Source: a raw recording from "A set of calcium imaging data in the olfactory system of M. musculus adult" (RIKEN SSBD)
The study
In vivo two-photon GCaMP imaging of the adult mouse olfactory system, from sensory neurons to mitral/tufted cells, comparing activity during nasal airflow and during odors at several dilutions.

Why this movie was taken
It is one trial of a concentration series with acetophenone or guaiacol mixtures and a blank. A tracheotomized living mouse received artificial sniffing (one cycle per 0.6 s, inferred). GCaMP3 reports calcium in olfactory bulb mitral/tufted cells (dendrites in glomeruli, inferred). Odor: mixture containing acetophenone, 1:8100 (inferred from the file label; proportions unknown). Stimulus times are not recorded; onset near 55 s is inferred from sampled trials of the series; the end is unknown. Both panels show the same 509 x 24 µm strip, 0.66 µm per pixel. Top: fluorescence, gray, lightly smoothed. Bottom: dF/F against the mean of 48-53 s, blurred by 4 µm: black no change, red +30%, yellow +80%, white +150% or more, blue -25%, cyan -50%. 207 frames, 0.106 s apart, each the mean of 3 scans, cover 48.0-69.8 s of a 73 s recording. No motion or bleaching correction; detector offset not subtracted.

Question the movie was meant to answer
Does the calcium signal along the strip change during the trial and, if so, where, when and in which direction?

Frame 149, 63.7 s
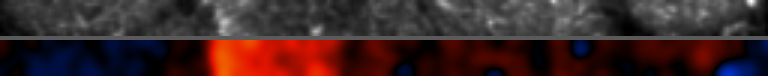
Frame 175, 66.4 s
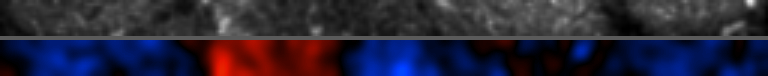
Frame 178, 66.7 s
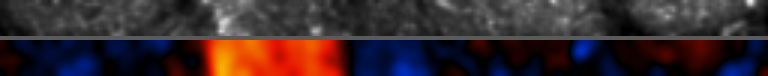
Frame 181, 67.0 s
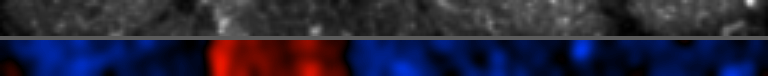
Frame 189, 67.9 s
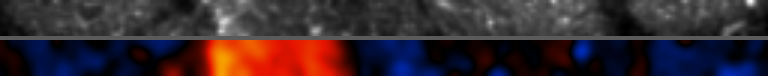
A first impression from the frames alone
Airflow-locked pulses grow for about 3 s after the odor response collapses, then fade. Seen: sustained calcium falls to 10-15% by 62.2 s. The 0.6 s pulses then go from 18-22% crests (62.5-63.1 s) to 30% (63.7 s) and about 44% (65.5 s), and shrink to 25% by 69.7 s. Notes: the blank lacks them and stronger acetophenone mixtures give larger ones. Established: simple washout of residual odor should give a monotonic fall. Inference: growth then decay needs a second process, such as recovery from adaptation or post-odor inhibition with residual odor present, or a slow build-up of excitability that raises the gain of each airflow input. This would be an aftereffect in which clean-air input is amplified in the glomerulus that has just responded.

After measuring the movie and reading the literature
One glomerulus becomes active again after odor ends
After the smell response collapses, one spot in the mouse olfactory bulb becomes active again for seconds in four of four odor trials and not in the one blank, with pulses timed closer to its clean-air rhythm than to its smell rhythm, but whether leftover odor drives this is untested.

The cause of this after-activity is untested: no odor, airflow or sensory-axon record exists, and airflow was never stopped after odor. What is seen is firm for one glomerulus in one mouse, with single trials.

After the odor response collapses, this stretch re-emerges with pulses at the 0.6 s airflow rhythm. Crests rise from about 20% at 62.5 s to 41.5% at 65.5 s and fall to 24% at 69.7 s. Re-emergence occurs in 4 of 4 odor trials and 0 of 1 blank; the rise and fall is complete in 3 of 4, since 1:300 is still rising at the end. The blank does have small airflow pulses, but they do not grow. Drift, clipping and three-scan averaging do not produce this.

The reader proposed amplified clean-air input. Pulses are indeed two to four times their pre-odor size, but troughs rise too, so a tonic drive is part of it.

Sniff timing adds information. During odor, crests come 61-153 ms early compared with clean air. Afterwards they move back in 4 of 4 trials: fully in two (-4 and +6 ms), nearly in one (-23), and only part way in guaiacol (-54). Where odor and post-odor calcium levels overlap, in two trials, timing still differs by roughly 70-110 ms. A simple continuation of the odor response is therefore unlikely in these two.

Other measurements point the other way. The left stretch keeps its odor timing for seconds after offset at 1:300 and 1:900, so odor probably still reached the nose. The odor phase advance also shrinks as the 1:300 response falls during odor, so a weak trace might show little advance. The nearly pulse-free after-activity next door fits a continuous drive, but cancelling pulses could mimic it.

My best reading, at about 0.5, is a drive that outlasts the odor, such as mucus-held odor acting as receptors recover, with airflow modulating it. The near-silencing at 1:300 during the odor itself supports recovery from adaptation or block. Re-inhaled residue is a strong rival at about 0.33; a pure gain change is about 0.12.

The nearest paper I opened reports OFF responses in juxtaglomerular neurons. Airflow rhythm and peripheral adaptation are also known. Iwata et al. 2017, the probable source, and the recalled odor-afterimage paper were not readable. What may be left as new is the return toward airflow timing. Photoionization at the nostril, stopping airflow after odor, axon imaging and repeats would decide it.

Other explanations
A. Lingering odor re-inhaled each cycle from tubing, valve or nasal air, with receptor recovery (about 0.33, raised on checking). For: odor trials only; stretch A keeps odor timing for seconds after offset in 2 of 4 trials; a weak trace may shift phase little. Against: main-stretch timing differs at matched level in 2 of 2 testable trials; stretch C after-activity has few pulses (Acp900 post mean 101, pulse 3; Acp8100 odor mean 97, pulse 55). The C argument is weak: odor and airflow pulses of opposite phase could cancel, and C after-activity occurs in 3 of 4 trials with pulses of up to 23 units.
B. Pure gain increase of clean-air input, no odor left (about 0.12). For: return to airflow timing, complete in 2 of 4; pulses 2-4 times baseline. Against: large tonic rise; other stretches' pulses are not enlarged; stretch A suggests odor remains at 1:300 and 1:900.
C. Release from inhibition recruited by odor: may shape the dip; not separable here.
D. Motion, bleaching, averaging or display artefact (<0.03): see checks.
E. Valve transient (<0.03): transients at about 55.3 and 61.4 s occur in the blank's left stretch without later growth in the main stretch.

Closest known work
Nearest opened: PMC3578271 (passages), OFF responses locked to odor offset in juxtaglomerular neurons. Same: excitation after odor ends. Different: other cells, no airflow-timed pulses in the passages read.
PMC7378796 (passages): sniff-locked sensory and mitral/tufted calcium; no post-odor rebound in the passages read.
PMC3027679 (passages): airflow alone entrains rat mitral/tufted cells; no aftereffect in the passages read.
PMC4585128 (passages): prolonged odor reduces later mitral/tufted responses for minutes through sensory adaptation; opposite sign.
PMC6397952 (passages): cells signalling concentration decrements within a sniff; shorter scale.
PMC5719977 (passages): adaptation to background odor.
PMC3610170 (passages): apparent offset responses from sniff bursts; here the period is unchanged.
PMC8275716, PMC5890244 (searched inside): nothing matching found.
Not opened: Iwata et al. 2017; Patterson, Lagier and Carleton 2013 'odor afterimage' (recalled; searches in checks did not return it), probably closer than any opened.
Left as possibly new: the return of after-activity toward airflow timing, in one glomerulus.

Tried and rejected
Lateral shift: 0.34 px (0.22 µm) or less in the main movie and 0.44 px or less in all. Clipping about 0.04% of pixels. Three-scan averaging: simulated pulses with 60 and 100 ms shifts came back as 63 and 103 ms, 0 as 3 ms. Frame spacing is 0.106 s, so each cycle has under 6 samples. The excerpt ends at 69.8 s, which hides the outcome at 1:300 and the end of the fade. Detector offset changes percentages but not timing. Axial drift cannot be measured from one plane, but neighbours do not pulse with the stretch.
Sinusoid fits and crest times agree in direction in 4 of 4. The blank's main-stretch timing stays put: odor period +15 [-10,44], post -3 [-39,38] ms.
Rejected: full return to airflow timing in all four trials (2 of 4 only); stretch C as strong evidence against inhaled residue; a simple dose rule for rise time (maxima 65.5, 64.4 and at least 69.3 s for 1:8100, 1:900, 1:300). A guessed PMC id failed; all ten searches were used.

